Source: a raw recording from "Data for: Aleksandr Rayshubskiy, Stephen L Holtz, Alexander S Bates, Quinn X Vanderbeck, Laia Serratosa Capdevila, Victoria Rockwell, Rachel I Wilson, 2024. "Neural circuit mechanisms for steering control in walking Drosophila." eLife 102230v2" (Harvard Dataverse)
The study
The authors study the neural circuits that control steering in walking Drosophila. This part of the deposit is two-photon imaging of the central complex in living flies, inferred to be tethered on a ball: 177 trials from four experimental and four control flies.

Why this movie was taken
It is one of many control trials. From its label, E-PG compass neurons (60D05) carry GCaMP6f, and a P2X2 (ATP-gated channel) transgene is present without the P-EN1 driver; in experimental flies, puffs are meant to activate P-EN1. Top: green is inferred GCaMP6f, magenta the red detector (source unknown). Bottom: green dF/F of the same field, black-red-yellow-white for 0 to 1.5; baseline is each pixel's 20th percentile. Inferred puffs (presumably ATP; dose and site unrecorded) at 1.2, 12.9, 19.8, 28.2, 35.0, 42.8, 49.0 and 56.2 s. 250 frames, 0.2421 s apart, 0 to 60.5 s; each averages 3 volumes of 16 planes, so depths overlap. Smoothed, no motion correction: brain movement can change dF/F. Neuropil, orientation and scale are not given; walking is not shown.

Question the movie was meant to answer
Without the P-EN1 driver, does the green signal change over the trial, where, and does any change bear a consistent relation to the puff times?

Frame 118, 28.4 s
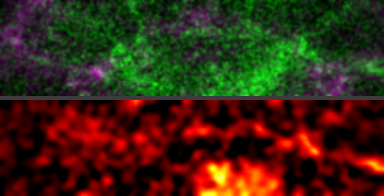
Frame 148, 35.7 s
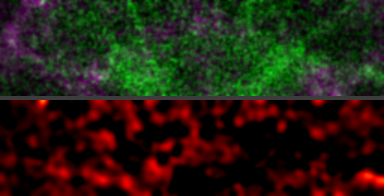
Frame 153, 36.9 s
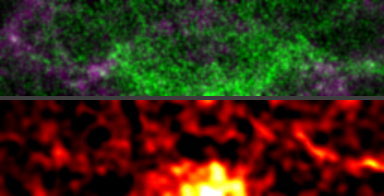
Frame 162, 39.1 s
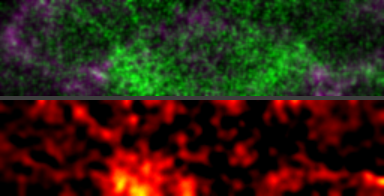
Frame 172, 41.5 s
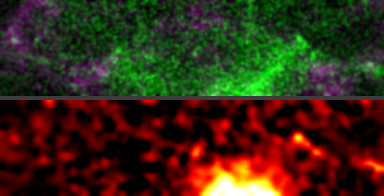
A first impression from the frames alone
Weak intermediate patches complete a possible full lap of the E-PG bump between two surges. Seen: the surge starts near the lower midline at 32.1 s and sits on the strand side at 32.8 s. At 34.5 s the lower edge is quiet, but a moderate cluster stands in the upper arch on the strand side. At 36.2 s weak signal lies in the opposite half, and at 36.9 s the midline surges again. The notes called 34.5 s the end of the surge and did not use this cluster. Similar partial sequences occur at 18.2 to 24.1 s (strand side, upper arch, lower opposite half at 22.4 s, midline) and at 45.9 to 50.1 s (strand side, upper arch at 46.7 s, upper arch plus opposite half at 48.1 to 48.4 s, midline). Inference: the 'quiet' intervals may hold a dim bump on a far or out-of-focus part of the ellipsoid body, so the surges would be successive laps instead of separate bursts. The weak patches are close to the noise.

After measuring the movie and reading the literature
Fly compass signal dims between surges, not off
In one gap between two bright surges, a faint patch of activity crossed the poorly visible top of a fly's ring-shaped compass, so the signal probably went about once around the ring, but most other gaps gave no such clear crossing and some showed it turning back.

What cannot be tested comes first: no separate planes and no walking record are available, so neither the cause of the dimness nor fly turning is known, and one fly carries all the evidence for laps.

E-PG neurons hold the fly's heading as a bump of activity that moves around the ring-shaped ellipsoid body. Here the bump flares at the bottom of the ring and seems to vanish between flares. The reader suspected that faint patches from 32 to 37 s were the same bump crossing the dim upper arch.

Most of that observation holds. After the flare leaves at the right near 33 s, the upper right brightens at 34.4-34.9 s, the top and upper left at 35.1 s, the left at 35.3-35.6 s, and the bottom from 36.6 s. The patches appear in both halves of an interleaved pixel split. The sweep beats surrogates that keep each sector's own persistence (p 0.002), and only about 1-2% of windows in the movie score as high, whatever ring outline is used. Red shows no sweep and motion correction changes nothing. The patch near 36.2 s is at noise, a rank-order test was not significant (p 0.15), and the strands gave no independent support. A full lap therefore has a short unseen stretch, and I put it at about 0.6.

The general claim, that flares are successive laps, is not established. Across four movies of this fly, forward sweeps passed in 8 of 35 gaps against 2 backward; only 4 of 35, in two movies, combined a sweep with large winding, and only one, not this one, survived Bonferroni. The reader's two other examples failed (p 0.056, 0.156). In this movie five of ten intervals wind within 62 degrees of zero. Trial 18 disagrees outright: its large windings are backward while its sweeps are forward. The test is also weak, catching 1 of 3 bright sweeps in another fly, and off-ring regions passed 7 of 70 times. What does repeat, in 4 of 4 fly01 movies, is reproducible signal in the dim upper arch.

Processing could produce part of this. Averaging 3 volumes of 16 planes merges depths, the field crops the lower ring, and smoothing links neighbouring pixels; whole-ring phase points upward by default when the bottom is dark, which can invent winding. The upper-only sweep avoids the last problem, not the first.

The source paper already reports a single bump that often moves spontaneously in controls, and PMC5440168 unwrapped the same rotation with heading recorded. The result is ordinary: a caution against reading dark intervals here as a silent compass.

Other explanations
1. Noise between separate bursts: for, 36.1-36.3 s is at noise and most gaps fail the sweep test; against, split-half and next-frame agreement and this gap's p 0.002-0.003. About 0.1 for this gap.
2. Bump crosses the arch partly, fades, and a new bump forms at the left or bottom: not excluded by the 36.1-36.3 s hole. About 0.25.
3. Normalisation: with the bottom dark a z-scored phase points up by default and can add false winding. Whole-ring windings, including those above, share this bias; the upper-only sweep does not.
4. Edge effect: a fading right tail followed by a rising left edge mimics a sweep. Trimming gap edges leaves this gap but removes 47.0-49.1 s.
5. Movement: small shifts, correction changes nothing, no red sweep. About 0.03. Not checked in the other movies.
6. Puff at 35.0 s, inside this sweep: the patch precedes it (34.4-34.9 s), and mean phase change near puffs is 89 deg against 96 overall in this movie. In trials 10 and 18 it is slightly larger near puffs (82 against 73; 116 against 92), untested for significance. About 0.05.

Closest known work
PMC12279373 (opened by passages): same dataset; a single bump that often moves spontaneously in controls. Left over: only this trial's dim upper-arch passage.
PMC5440168 (opened by passages): nearest earlier result; E-PG bump unwrapped into 16 sectors tracks heading in darkness, and its amplitude varies with angular velocity. Same phenomenon with heading recorded. Nothing new in kind is left.
PMC12321575 (abstract only): bump height and width change with cue informativeness; a possible biological cause of dimming.

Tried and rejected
Frame-shuffle sweep test: ignores autocorrelation, so its p values are too small; it gave mean edge-trimmed p 0.003, 0.16, 0.017, 0.009 for main, trials 10, 18, 06. Replaced by a check.
A check controls: off-ring regions gave forward 7 of 70 and backward 5 of 70 at p<0.05, slightly above the nominal rate. Positive control: only 1 of 3 windows I chose as visible bright sweeps in fly02 passed (p 0.011; others 0.174, 0.168), so the test is insensitive and a failed gap is weak evidence of no sweep.
Pooled upper-arch rotation 0.16 against null -0.75 to 0.75: no net direction. Lagged sector correlations: no single direction. Strands as independent read-outs: the right lateral strand falls and returns with the bottom surge, vertical strands show no clear order, so they add no support for the crossing. Off-ring split-half was 0.43 and 0.56, so next-frame agreement (0.15-0.19 off ring, 0.57 on) is the safer measure. Net winding 2016 deg: not used, biased, and varied 1659-2376 by correction. Inner/outer split abandoned because the outer ring leaves the field. Script error, a check.

